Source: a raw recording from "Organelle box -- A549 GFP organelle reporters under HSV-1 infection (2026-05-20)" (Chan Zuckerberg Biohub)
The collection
Live A549 human lung adenocarcinoma cells, each well carrying one of eight GFP-tagged organelle markers, are filmed uninfected or infected with mCherry-tagged herpes simplex virus 1 (HSV-1) on a spinning-disk confocal. With this marker there are 16 infected fields (well B5) and 9 uninfected fields (well A5); fields of one well may overlap and are not independent replicates.

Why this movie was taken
It is one infected field, MOI 3, well B5, not chosen for what it shows. Top left: GFP-tagged RPL36, a ribosome marker, as a maximum projection that may not span the whole cell depth. Top right: label-free phase, one plane, reconstructed from brightfield. Bottom left: the virus's mCherry, which fills infected cells, one plane. Bottom right: Hoechst (DNA), one plane. There are 8 frames, at 0, 3, 6, 9, 12, 15, 18 and 21 h after virus was added; 0.349 µm per pixel. Cells can move, divide or detach unseen between frames. Fluorescence is reduced in size and shown at fixed contrast with gamma 0.7; the brightest parts can saturate. Bleaching, drift and focus are not corrected.

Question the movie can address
Do the ribosome marker, cell shape, viral mCherry and DNA stain change over 21 h after virus addition, and if so when and in which cells?

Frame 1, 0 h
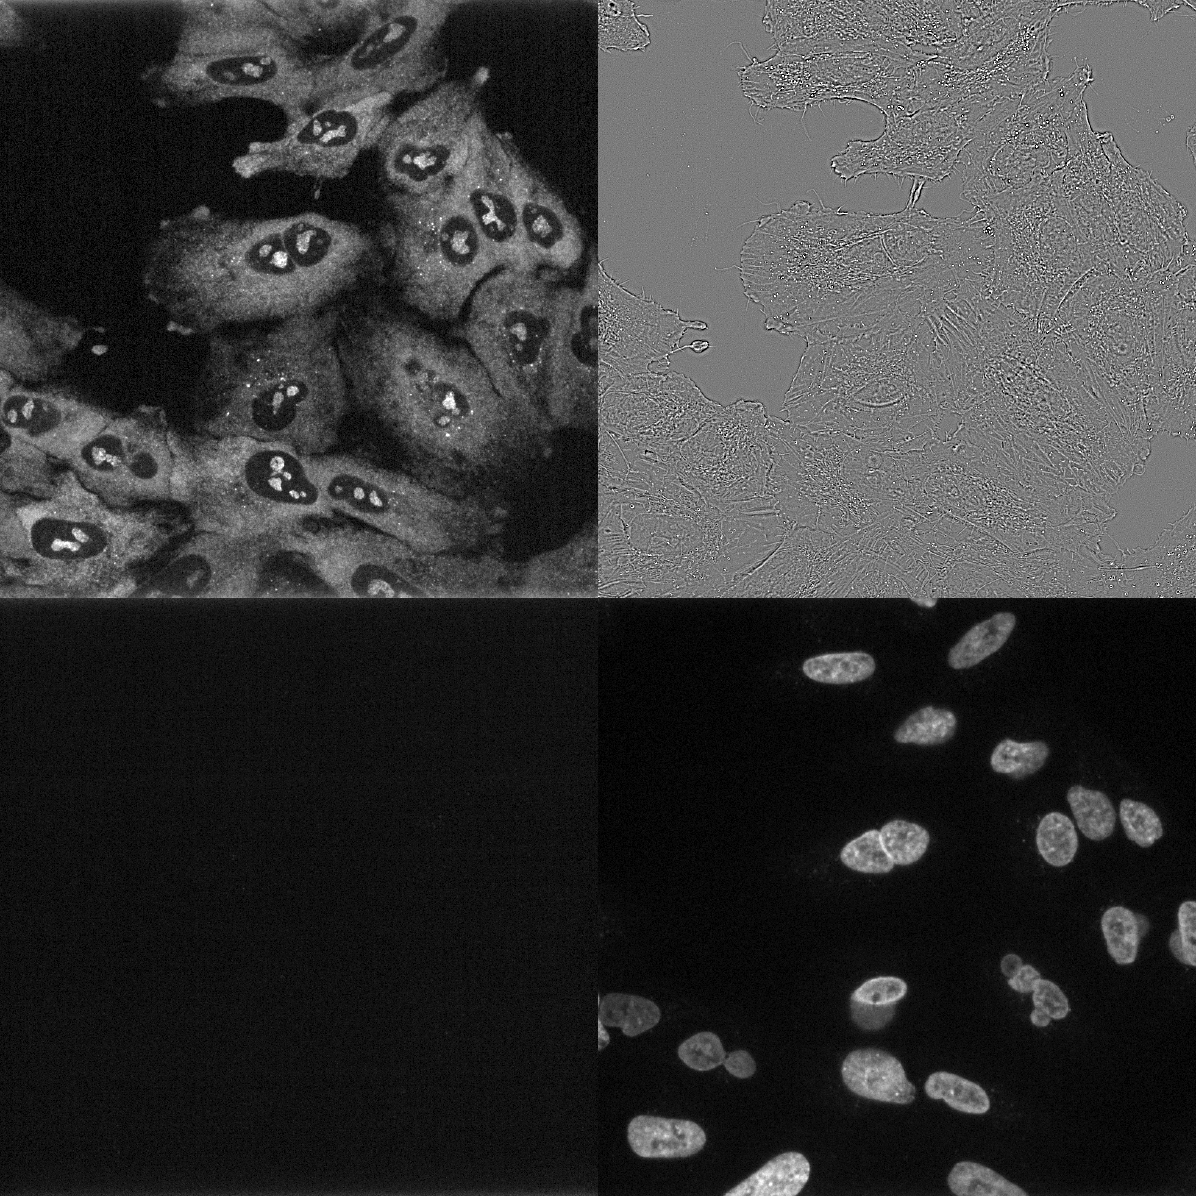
These A549 lung carcinoma cells are busy making ribosomes, and GFP-RPL36, a large-subunit protein, marks both ends of that pathway. Ribosomal proteins are made in the cytoplasm, imported into the nucleus and assembled with rRNA in nucleoli, and the subunits are then exported to translate. Accordingly, RPL36 is brightest in one to several irregular nucleoli per nucleus, scarce in the surrounding nucleoplasm and spread through the cytoplasm, though total signal cannot separate assembled ribosomes from free protein.

HSV-1 will test this economy. In other work, its genome enters the nucleus, viral genes are expressed in a cascade, replication compartments displace host chromatin, and the virus degrades many host mRNAs while using host ribosomes to translate its own.

At 0 h the cells look uninfected: no viral mCherry rises above background, as expected before viral genes are expressed, although this cannot show which cells virus has already reached. The cells are flat and well spread, with thin protrusions at free edges and close contacts elsewhere. Hoechst shows textured chromatin with dark holes that probably correspond to nucleoli. A few nuclei are already lobed or accompanied by small satellite bodies, probably from earlier faulty divisions in this tumour line, so such shapes cannot later be credited to the virus.

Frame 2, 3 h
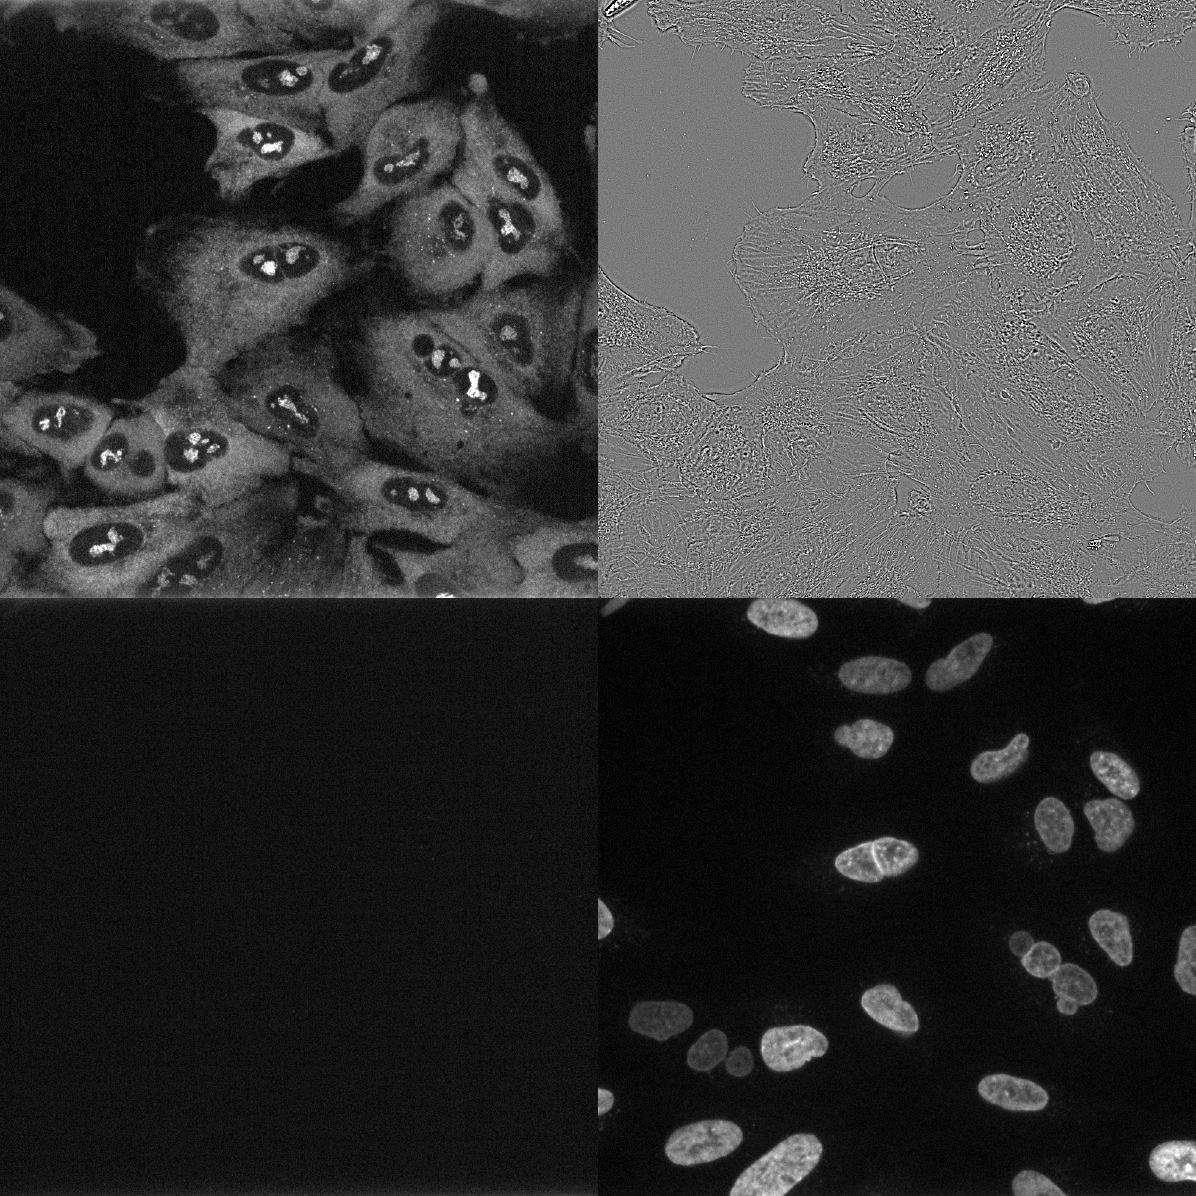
Three hours in, the cells still behave like a healthy, motile epithelial sheet, with infection silent at the level of the reporter: viral mCherry remains at background everywhere. In other work, HSV-1 can enter and begin immediate-early expression within this time, so a dark reporter does not mean virus-free cells; detectable mCherry needs enough protein made and matured.

The cells have crawled and exchanged positions but stay flat and attached, covering as much ground as at 0 h, with fibrous texture and protrusions intact, so the actin cytoskeleton probably still supports traction. Chromatin keeps its texture, with no clear clearing or pushing to the nuclear rim. The touching nuclear pair and the multilobed nucleus both persist, supporting the earlier view that such shapes predate infection.

RPL36 remains nucleolar. Nucleoli look brighter in a few cells, notably the multilobed one, but the typical nucleolus in the field does not brighten, so this is not a field-wide response. In the brighter cells more ribosomal protein may be entering or lingering, or their nucleoli may simply lie better within the imaged depth.

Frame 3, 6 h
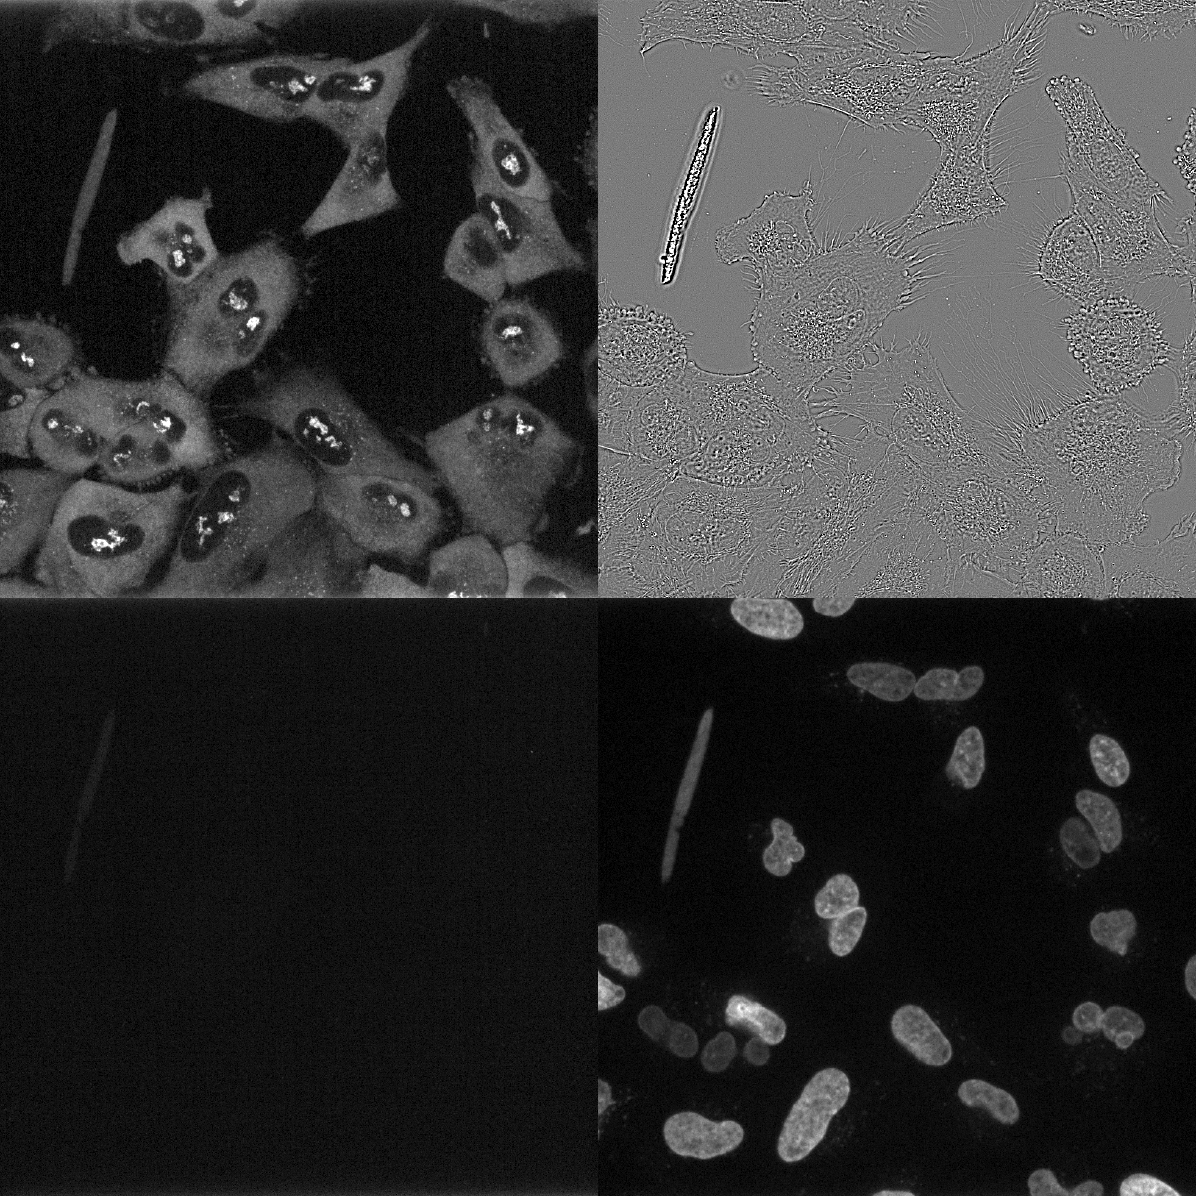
The cells have lost much of their spread area between 3 and 6 h, and the sheet is pulling apart: cells cover about 66% of the field at 3 h and 52% now. Gaps open where neighbours met, and many margins bear fine radial threads, probably retraction fibres left where adhesions still hold as the cell body contracts. The multinucleated cell has a much smaller footprint, and one cell beside it is compact with a knobbly edge. Weakened adhesion or a shift in actomyosin tension could drive this. Uninfected fields keep spreading over the same interval, so infection or exposure to virus is the likelier cause than imaging alone, although the wells differ; in HeLa cells, HSV-1 cytopathic change was seen from 8–10 h (PMC6249643).

Viral mCherry is still at background in nearly all cells, with at most a trace in the paired-nucleus cell; the faint rod glows in all fluorescence channels, so it is not viral expression. RPL36 stays in most nucleoli, several now more jagged or fragmented, suggesting reorganisation. One small mCherry-dark cell above the knobbly one is an exception: its nucleus shows no bright nucleolar RPL36 and its chromatin is thin and smooth, perhaps an early nuclear change, though imaging depth could contribute. Other chromatin shows no clear replication-compartment clearing. At the lower left, borders between several nuclei have become indistinct, which could be overlap or fusion.

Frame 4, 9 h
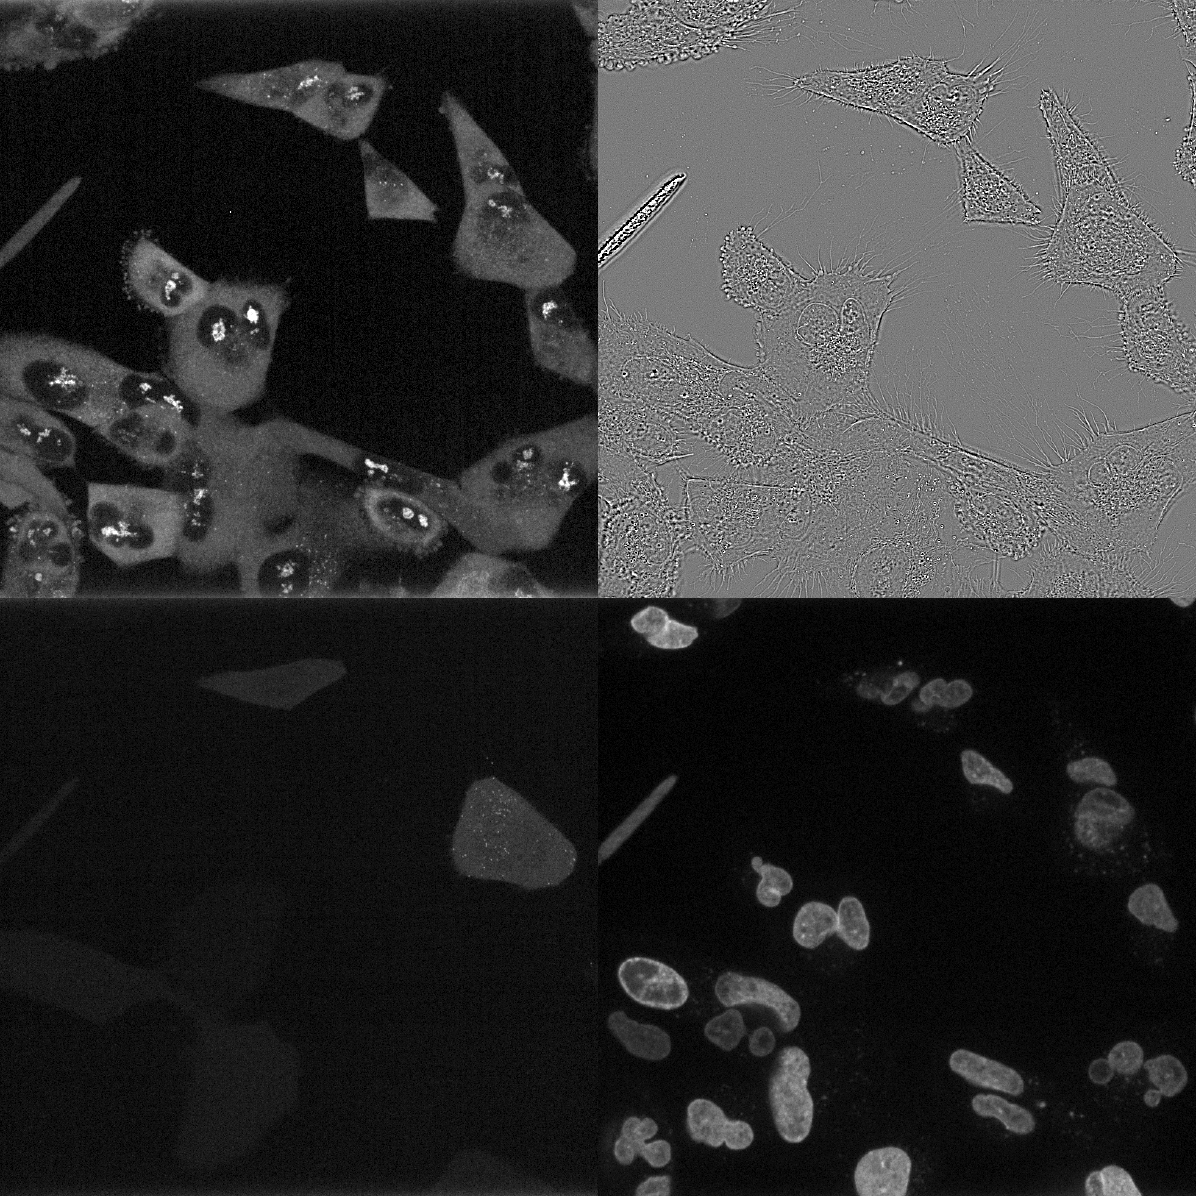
Viral gene expression has now crossed the detection threshold, and unevenly: mCherry fills one polygonal cell, is weaker in a tapered cell, and is faint in a few cells of the lower cluster and in the paired-nucleus cell. Differences in viral dose, entry time or expression rate could explain this staggering; in other work, onset differs between cells by more than 3 h under a common protocol (PMC5671993). Dark cells may still be infected.

The two brightest cells also show nuclear change. Their RPL36 nucleoli are smaller or more broken up, and their nucleoplasm stands out less from the cytoplasm, suggesting disturbed ribosome assembly or nuclear remodelling, although focus and overlying cytoplasm could contribute. Chromatin in their nuclei is patchy, and a faintly mCherry-positive cell has a bright chromatin rim, as expected if replication compartments are pushing DNA outward. Nucleolar signal also falls in a small mCherry-dark cell, so the link is not exclusive.

The brightest cell now contains two overlapping nuclei where two cells adjoined at 6 h, one of them the small cell that already lacked nucleolar RPL36; overlap or fusion is possible.

Contraction continues across the field, with cell cover down from about 52% to 40%, and the small lobed-nucleus cell beside the paired one has developed a knobbly edge. Yet the cell that was knobbly at 6 h has respread, so individual cells can recover.

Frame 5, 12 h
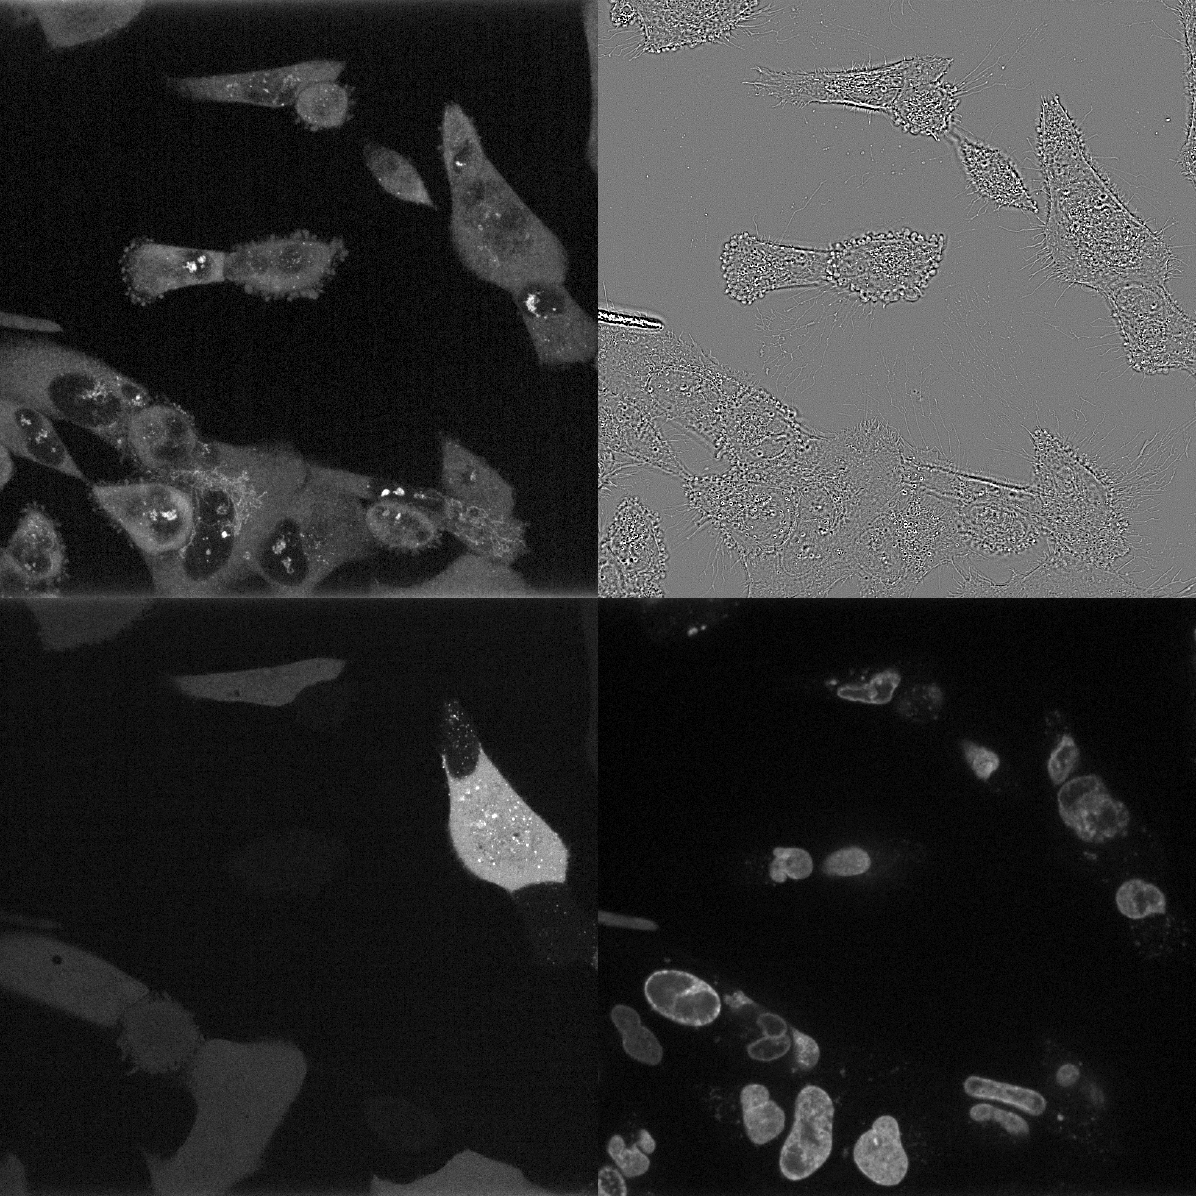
Infection is now spreading through its expression programme at very different rates. The polygonal cell's mCherry has risen about fivefold, the tapered cell and several lower-cluster cells rise more modestly, and others remain near background. Both neighbours of the bright cell, dark at 9 h, now hold mCherry puncta together with a weak diffuse fill. Their borders with it are sharp, which argues against fusion. The former paired-nucleus cell keeps its faint fill.

The brightest cell still contains two overlapping nuclear bodies, one rimmed around a dark interior and one granular. Its RPL36 nucleoli have shrunk to faint remnants, consistent with failing ribosome assembly; in other work, HSV-1 draws ribosome biogenesis factors out of nucleoli and away from ribosomal RNA (PMC12204162). In an mCherry-positive lower-left nucleus, chromatin forms a rim and strands around dark interiors, probably replication compartments.

Some cytoplasm gains a reticular RPL36 pattern, perhaps ER-bound ribosomes or aggregates; it also occurs where mCherry is dim, so its cause is unclear.

Several cells have contracted with knobbly edges, including the former paired-nucleus cell, while the brightest stays spread: rounding does not track reporter level. Nucleoli are hard to see in the contracted cells, whose taller bodies may lift them out of the imaged depth.

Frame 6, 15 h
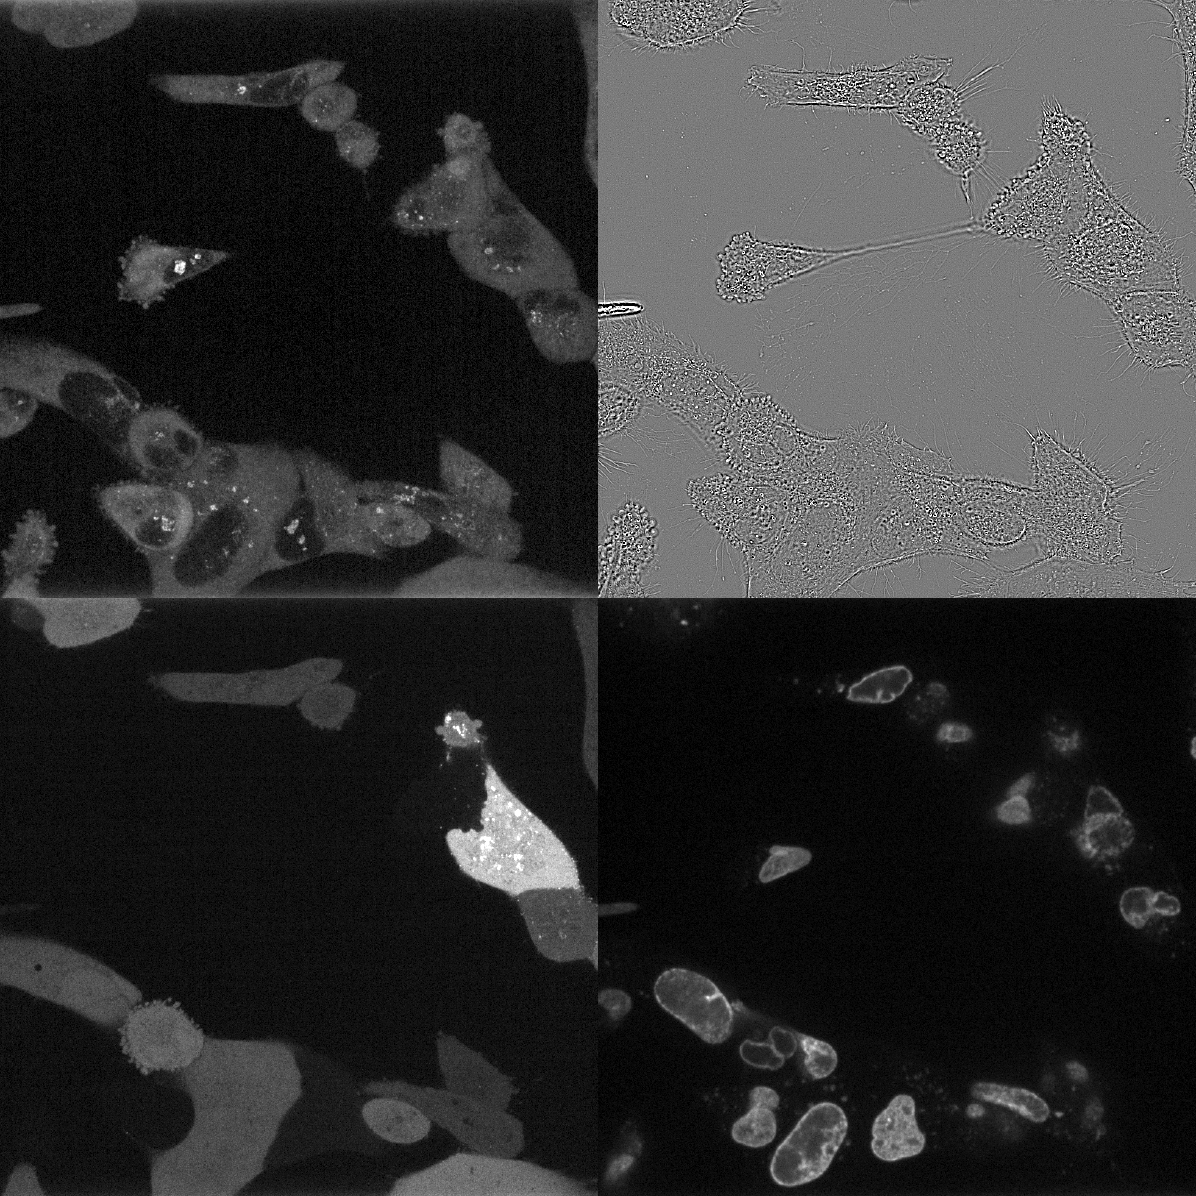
Viral expression has now reached most cells in the field, and the late starters are catching up. Both neighbours of the brightest cell, weakly filled and punctate at 12 h, now have a strong diffuse fill. The puncta could have been material taken up from that cell, but they accompanied the weak fill, so delayed expression from the original inoculum fits as well. Sharp borders still argue against fusion.

As the lower neighbour fills, its compact RPL36 nucleolus breaks into dim specks, linking nucleolar disruption to infection more closely. In the lower-right group, where mCherry has also risen, nucleolar RPL36 is reduced to ragged pieces. The mCherry-dark cell in the open area keeps bright nucleoli. In the tapered cell and lower cluster, nuclei enlarge and chromatin thins to a rim, probably around expanding replication compartments. The reticular RPL36 pattern has mostly given way to scattered puncta, so it was transient.

The former paired-nucleus cell has probably migrated against the brightest cell: the newcomer has two nuclei, the same faint mCherry, and a long tether back to its former partner. Motility therefore persists in a cell already weakly expressing virus. The narrow neighbour has rounded up. The small mCherry-dark spindle cell has also rounded, against the tapered pair, with a compact nucleus. The brightest cell still holds two nuclear bodies, one rimmed and one granular.

